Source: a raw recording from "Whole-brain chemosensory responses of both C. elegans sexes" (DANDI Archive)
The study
The authors image calcium across the neurons of adult C. elegans hermaphrodites and males while food, pheromone, odour, salt, osmotic and toxic cues flow past the nose in random order, and compare chemosensory responses between the sexes.

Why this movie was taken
It is one recording of many in that collection, not chosen for what it shows. This adult hermaphrodite (NeuroPAL strain with GCaMP6s in all neuronal nuclei) gets plain buffer as a flow-switch control, its first presentation in the recording, from 15.0 to 30.1 s; buffer also flows before and after. The worm is folded in a U-shaped microfluidic trap. Left panel: whole field, head on the right (nose up), tail on the left, mid-body out of view; green is GCaMP6s (brighter means more calcium), magenta a calcium-insensitive red marker of neuronal nuclei. Small specks along the body can be gut autofluorescence. Right panel: the same head enlarged 2x, GCaMP6s alone in gray. Left-panel pixels are 0.4 µm. 160 spinning-disk volumes cover 0 to 59.77 s, about 0.38 s apart, each a maximum projection of 23 planes, so depth is lost and nuclei can overlap. Contrast is fixed; motion and bleaching are uncorrected.

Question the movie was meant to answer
Does GCaMP6s signal in head or tail neurons change when the flow is switched between identical buffers, and if so, when and where?

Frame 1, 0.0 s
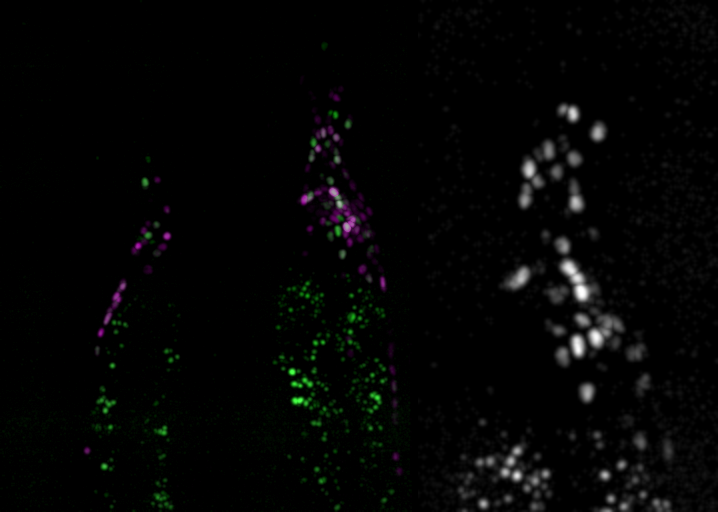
The worm's head ganglia surround the pharynx. Amphid sensory neurons, whose cell bodies lie mostly behind the nerve ring, send dendrites to the nose, where cilia sample the flowing fluid. Their axons enter the nerve ring and drive interneurons and motor neurons. In the tail, lumbar ganglia include the phasmid sensory neurons. Depolarization opens voltage-gated calcium channels, and nuclear GCaMP6s reports the calcium rise with some smoothing and a slow decay.

Exchanging identical buffers should add no chemical cue, so the switch tests for responses to flow or pressure, against ongoing network activity.

The two labels need care. In other worms of this collection the marker-labelled signal, not the GCaMP6s-labelled one, makes large transients: one nucleus brightens about sevenfold when salt arrives. In others it changes fourfold while the same nucleus's GCaMP6s-labelled signal stays almost flat. The labels are therefore probably interchanged, and I read the marker-labelled signal as the probable calcium signal and the other as mostly stable fluorescence with a weak calcium leak.

At 0 s, 15 s before the switch, neurons in the head and tail ganglia and along the ventral cord differ widely in both signals. One frame cannot separate calcium from expression. The specks behind the head ganglia are probably autofluorescent gut granules.

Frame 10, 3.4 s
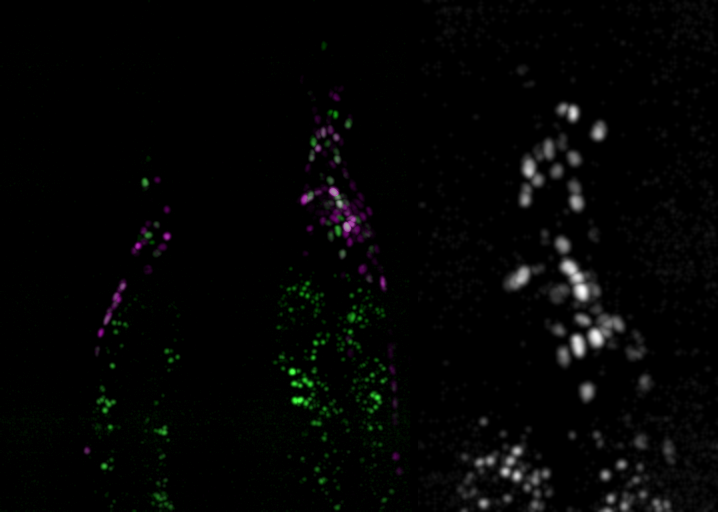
The head and tail neurons mostly hold their baseline in steady buffer, with no clear calcium rise over these 3.4 s. In the probable calcium signal a few cells are drifting down instead: a nucleus at the rear ventral edge of the head ganglia, one deeper in the posterior ganglia and a ventral cord nucleus in the tail each lose roughly a tenth. Such falls could be the tail of earlier activity, because nuclear GCaMP6s typically decays over seconds, although bleaching or a slight shift in depth is also possible over so short a window.

The GCaMP6s-labelled signal, which leaks only weakly with calcium, stays steady in the bright nuclei, and its small variations are no larger than the flicker between volumes. Its steadiness therefore says little about activity.

The nuclei barely shift relative to one another, so the head is nearly still and movement adds little to the signal here. This gives a mostly quiet reference for the switch, still more than 11 s away.

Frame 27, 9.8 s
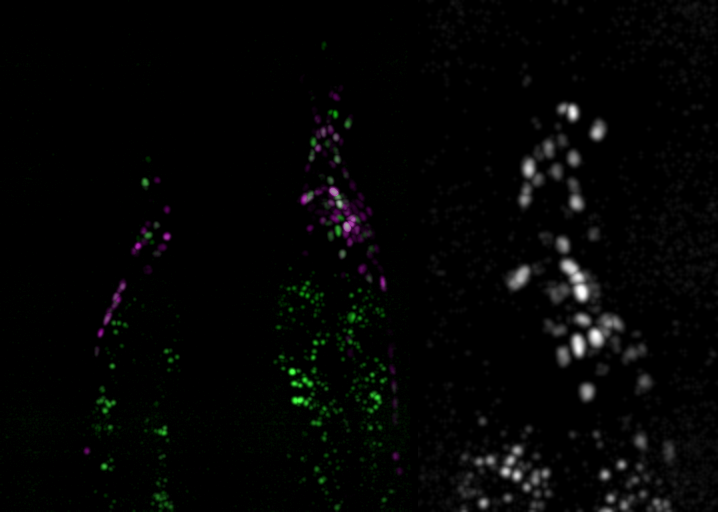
One neuron in the ganglia just behind the nerve ring becomes active in steady buffer. Its probable calcium signal starts to climb near 4.5 s and is about 2.5 times higher by 9.4 s, while the surrounding cells do not brighten with it. The GCaMP6s-labelled signal shows the weak copy expected of a calcium leak, as a faint brightening of the same nucleus. Nothing in the flow has changed, so this is spontaneous: the network is not silent before the switch, and a later rise in this cell would need care before being called a response.

The foremost nuclei, ahead of the anterior ganglion, stay flat, and a cell deeper in the posterior ganglia keeps dimming. The tail ganglia show no clear transient.

In other recordings of confined worms, groups such as the reversal neurons AVA and the opposing RME motor neurons alternate between long high and low states (PMC13661047). No coordinated switch of that kind is visible here; one active cell could be a local event or part of a group too dim to see. The buffer switch is about 5 s away.

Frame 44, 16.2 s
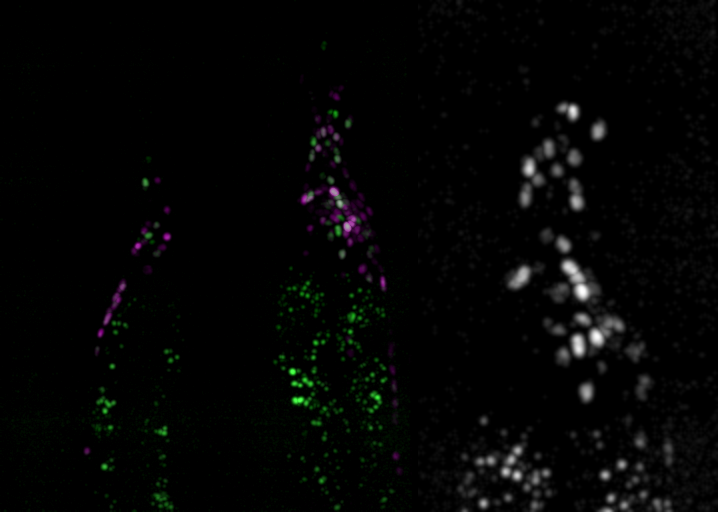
The network carries its own activity into the switch. The neuron behind the nerve ring that had just peaked loses much of its probable calcium signal before 15.0 s, a fall over seconds that fits GCaMP6s decay. A nucleus in the dorsal-side cluster behind the ring has been brightening since about 12 s, and one deeper in the posterior ganglia keeps dimming. These three began before the switch, so the new stream did not start them.

The first 1.2 s after the switch bring no large response. A small nucleus in the foremost cluster, ahead of the anterior ganglion, is slightly above its flat baseline at 16.2 s, which is too little and too early to judge. The GCaMP6s-labelled signal keeps its level in the bright head and tail nuclei.

The tissue is nudged sideways by about 0.05 µm at the switch, in head, gut and tail together. That common shift points to a small change in flow or pressure on the body rather than a flinch by the worm. The next few seconds are the real test.

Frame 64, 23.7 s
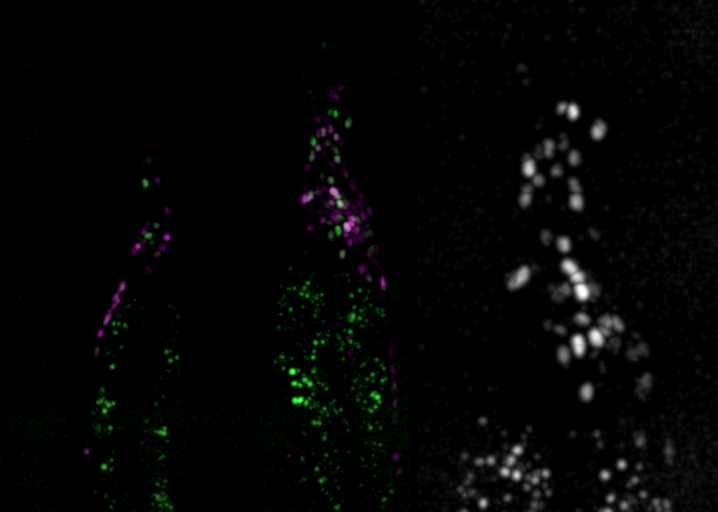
A small nucleus in the foremost cluster, ahead of the anterior ganglion, responds as the new buffer stream runs. Its probable calcium signal climbs from about 16 s, reaches roughly 2.4 times baseline by 19 s, and then holds. Its close neighbours show no matching step, so a shift of the whole region in depth is unlikely. It may be a pharyngeal neuron of the anterior bulb, but position alone cannot identify it. Identical buffer offers no new ligand, so a change in flow or pressure is a likely cause; nose-tip neurons such as OLQ and CEP sense gentle touch (PMC3145979). A trace chemical or oxygen difference between the streams, or coincidence, could also explain it.

Other cells change with looser timing. The neuron behind the nerve ring makes a second transient, as it did before the switch, and the dorsal-side nucleus that was already rising peaks near 19 s. A ventral-side nucleus near the ring also brightens by nearly half.

The tail ganglia show no clear response. The bright nuclei hold their GCaMP6s-labelled signal, which would miss a cell whose leak is so faint.

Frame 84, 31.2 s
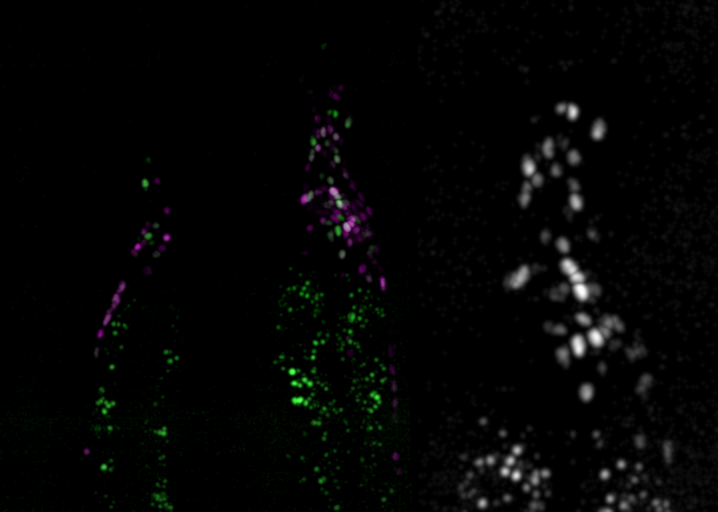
The foremost nucleus stays active for as long as the new stream runs. Its probable calcium signal holds near 2.5 times baseline to 30.1 s and only starts to slip in the first second after the switch back. A plateau that spans the presentation looks like a sustained response to the stream, rather than a brief startle to the valve.

Most other activity follows its own course. The neuron behind the nerve ring and the dorsal-side nucleus lose the signal they gained. Two separate cells, one at the rear ventral edge of the head ganglia and one on the ventral side at the level of the ring, begin small rises near 26 and 28 s. Both start before the switch back, so it did not trigger them.

The tail ganglion nuclei are steady. At the switch back the tissue is nudged sideways again, by about 0.1 µm in the opposite direction and in head and tail alike, so the flow change does reach the body. Off responses, like those of sensory cells whose activity rises when a cue is removed, need longer than 1.1 s to judge through nuclear GCaMP6s.

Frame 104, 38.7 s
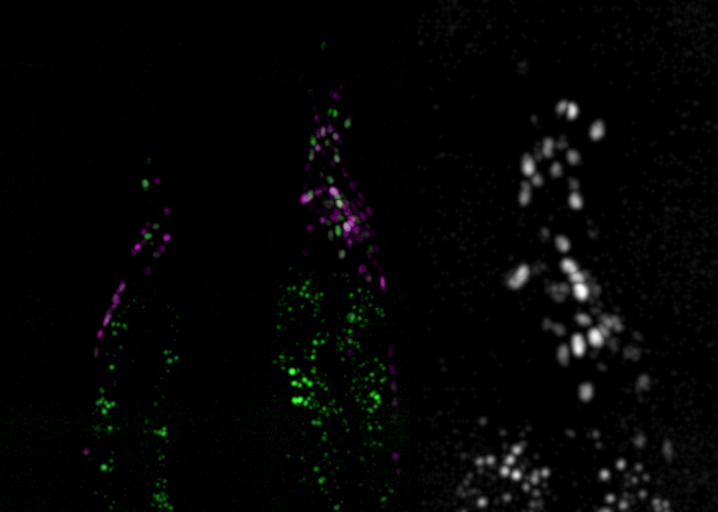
The foremost nucleus switches off after the original stream returns. Its probable calcium signal falls over about 7 s and is near baseline by 38.7 s, a pace that fits GCaMP6s clearing after calcium entry stops. The cell has now turned on within about 1 s of one exchange and started to turn off within about 1 s of the other, which makes flow-locked activity more likely than coincidence, though one presentation cannot prove it.

A nucleus deep in the posterior ganglia doubles from about 31.6 s. It could be an off response, but it had been dimming since before the first switch, so a slow spontaneous cycle fits as well. A ventral cord nucleus in the tail makes a brief rise, peaking near 33.5 s, and a faint nucleus on the side of the head away from the ventral cord starts brightening near 35 s. The two ventral-side head cells return from their small rise.

The tail ganglion nuclei do not respond clearly and the head makes no visible movement. The GCaMP6s-labelled signal shows little of this beyond slow dimming in some bright nuclei.

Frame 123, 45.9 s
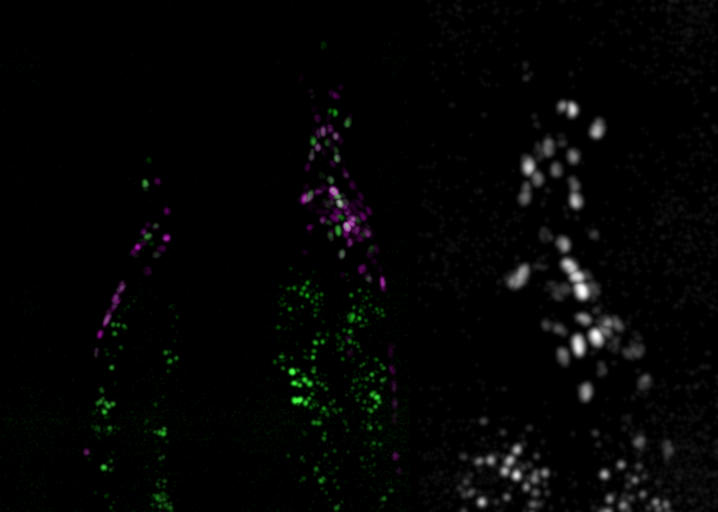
Two ventral-side head neurons begin to fire up together late in this interval, 13 s or more after the switch back. The nucleus at the rear ventral edge of the head ganglia, near the start of the ventral cord, brightens from about 43 s, and the one on the ventral side at the level of the nerve ring follows within about a second. By 45.9 s their probable calcium signals have roughly doubled or more. These are the same two cells that rose slightly together around 30 s, so they are probably coupled or share input. Such a delay makes a response to the switch unlikely, and spontaneous network activity fits better.

The foremost nucleus stays near its baseline, so its activity has ended with the presentation. The faint nucleus on the side away from the ventral cord peaks near 41 s and stays raised, while the deep posterior cell drifts down. The tail ganglion nuclei stay near baseline and the head is still.

These transients show that this worm's neurons and the calcium indicator are working, although the clip includes no effective chemical cue.

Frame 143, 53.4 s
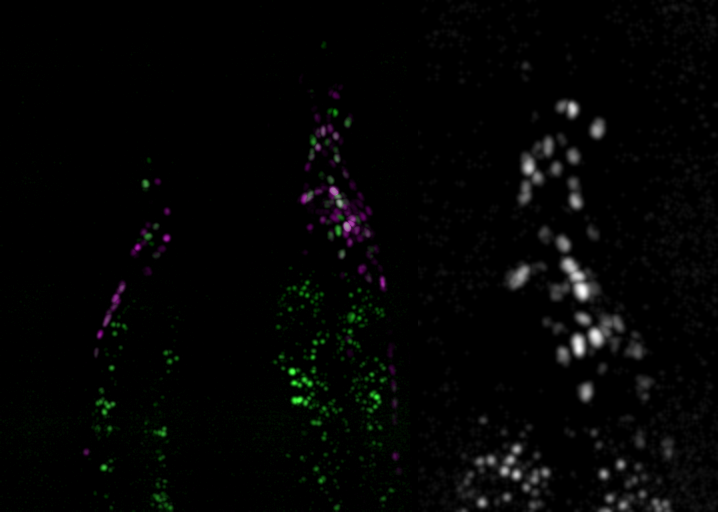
The two ventral-side head neurons carry the clearest spontaneous event of the recording. The nucleus near the start of the ventral cord peaks at about 47.7 s with three times its probable calcium signal of 38.7 s, and the one at the level of the nerve ring peaks near 49 s at more than twice. Both hold for several seconds and are declining by 53.4 s. Even the weakly leaking GCaMP6s-labelled signal brightens visibly in the rear cell, by roughly 60%. Neighbouring nuclei do not change with them, so a shift in depth is unlikely. Their shared rise and fall suggest common input or coupling, perhaps among motor neurons or interneurons of one ventral-side circuit, but their identities are unknown.

A ventral cord nucleus in the tail makes another transient, peaking near 51 s, and a dorsal-side nucleus ahead of the posterior ganglia rises more slowly. None of this follows the switch back in time.

The foremost nucleus remains at baseline. Several bright nuclei have slowly lost GCaMP6s-labelled signal, one of them by about a fifth, so they no longer keep their initial rank order; bleaching or slow drift could cause this.

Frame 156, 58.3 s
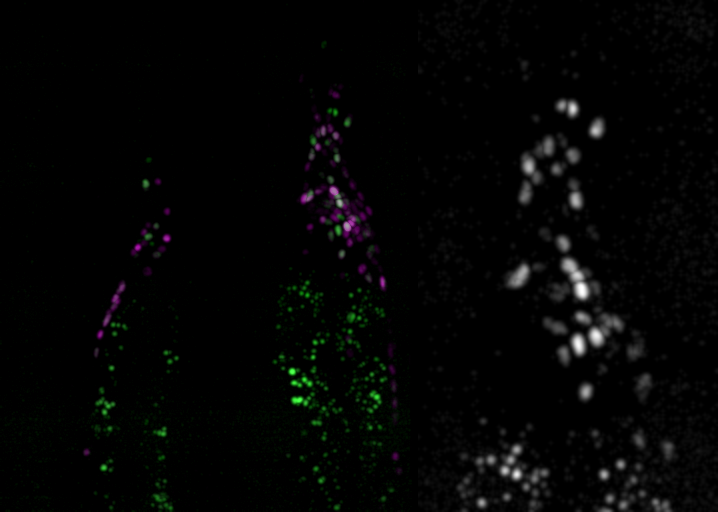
The two ventral-side head neurons return to rest. The nucleus near the start of the ventral cord and its partner at the level of the nerve ring each lose about a third of their remaining probable calcium signal over these 5 s and end close to the level before their event, at a pace that fits GCaMP6s decay after calcium entry stops.

The faint nucleus on the side of the posterior head ganglia away from the ventral cord brightens again, by about a tenth, and it is also a little clearer in the GCaMP6s-labelled signal. It did the same from about 35 s, so a small recurring calcium rise is likelier than noise. Starting so long after the switch back, it is probably spontaneous.

The foremost nucleus, the one cell that followed the presentation closely, stays at baseline 28 s after the return. The tail ganglion nuclei show no clear transient and the head is still. Many of the other nuclei change little, and the brightest few sit at the display ceiling in the probable calcium signal, so their activity cannot be judged.

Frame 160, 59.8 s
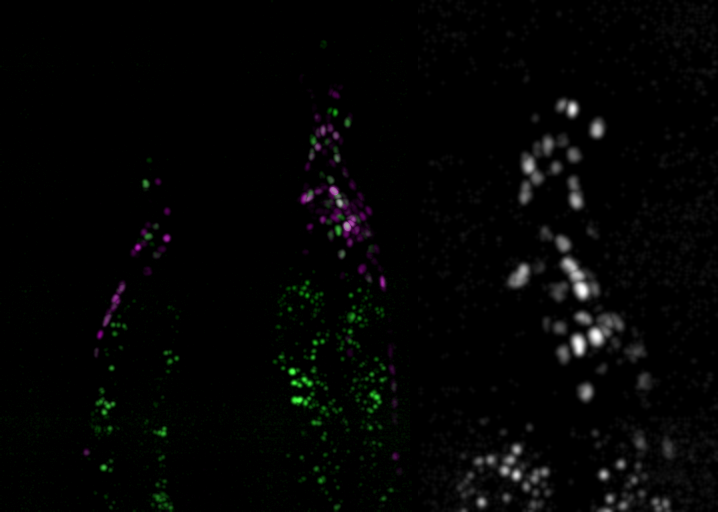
The head and tail neurons end the recording without a further response, 29.7 s after the switch back. The two ventral-side cells are at rest, and the foremost nucleus is at its baseline. The faint nucleus on the side away from the ventral cord keeps its raised probable calcium signal, so its second small rise is still in progress; the flicker of its GCaMP6s-labelled copy at this brightness is noise.

For the question asked, one small cell ahead of the anterior ganglion followed the presentation, rising about 1 s after the exchange at 15.0 s, staying up throughout, and falling after 30.1 s. Flow or pressure at the nose is a plausible cause, because the cilia met no intended chemical cue, but a difference between the streams or coincidence is not excluded. The other clear transients were spontaneous or only loosely timed.

This rests on reading the marker-labelled signal as calcium. In the GCaMP6s-labelled signal alone, neither exchange produced a time-locked change, and the bright nuclei mostly dimmed slowly. One presentation in one worm cannot establish a general rule.

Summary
Amphid cilia at the nose and phasmid cilia in the tail detect external cues. Their neurons drive interneurons and motor neurons, and depolarization admits calcium that nuclear GCaMP6s reports with a lag and slow decay.

The two labels are probably interchanged. In several worms of this collection the large transients are in the marker-labelled signal, while the GCaMP6s-labelled one carries only a weak copy. I therefore read the first as probable calcium.

Before the switch, one neuron behind the nerve ring was already active, peaking near 9.4 s. After the flow switched at 15.0 s, a small nucleus ahead of the anterior ganglion rose from about 16 s to 2.4 times baseline, held to 30.1 s, and was near baseline by about 38 s. Two ventral-side head neurons rose together from 43 s, peaked near 48 s and recovered by 58 s, too late to follow the switch. The GCaMP6s-labelled signal of bright nuclei had no clear time-locked step; it mostly dimmed slowly, and its rank order changed.

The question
Yes, probably, in one visible cell: the foremost nucleus turned on about 1 s after the exchange at 15.0 s and began to turn off about 1 s after the return. Compare 9.8, 23.7, 31.2 and 38.7 s in the marker-labelled signal. Its neighbours did not step with it, so a depth shift is unlikely. A deep posterior nucleus dimmed before and during the presentation and recovered after it, but its fall began too early to count. No tail ganglion neuron clearly responded. If the labels are right as given, there was no time-locked calcium change. In another worm given the same control, the foremost nuclei stayed flat, though they may not be the same cells. One presentation cannot establish a rule, and nuclei at the display ceiling or overlapping could hide changes.

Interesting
1. The foremost nucleus follows a buffer with no intended cue. It could sense flow or pressure, since all tissues are nudged about 0.1 µm or less at each switch, or a trace chemical or oxygen difference between the streams. I am fairly sure of the timing, not the cause. Repeated switches, swapped channels and NeuroPAL identification would test this.

2. Two ventral-side head neurons, one near the start of the ventral cord and one at the level of the nerve ring, share a small rise around 30 s and a large one around 48 s. They may share input or be electrically coupled. I am confident in the shared event, not in their identities. NeuroPAL colours and silencing one of the pair would help.

3. The foremost bright head nuclei creep about 0.7 µm toward the nose over the minute, while the rearmost barely moves that way. The head may be slowly lengthening as muscle relaxes, or settling in the trap. I am fairly sure of the shift, not its cause. Tracking nuclei in 3D, with and without muscle paralysis, would test this.

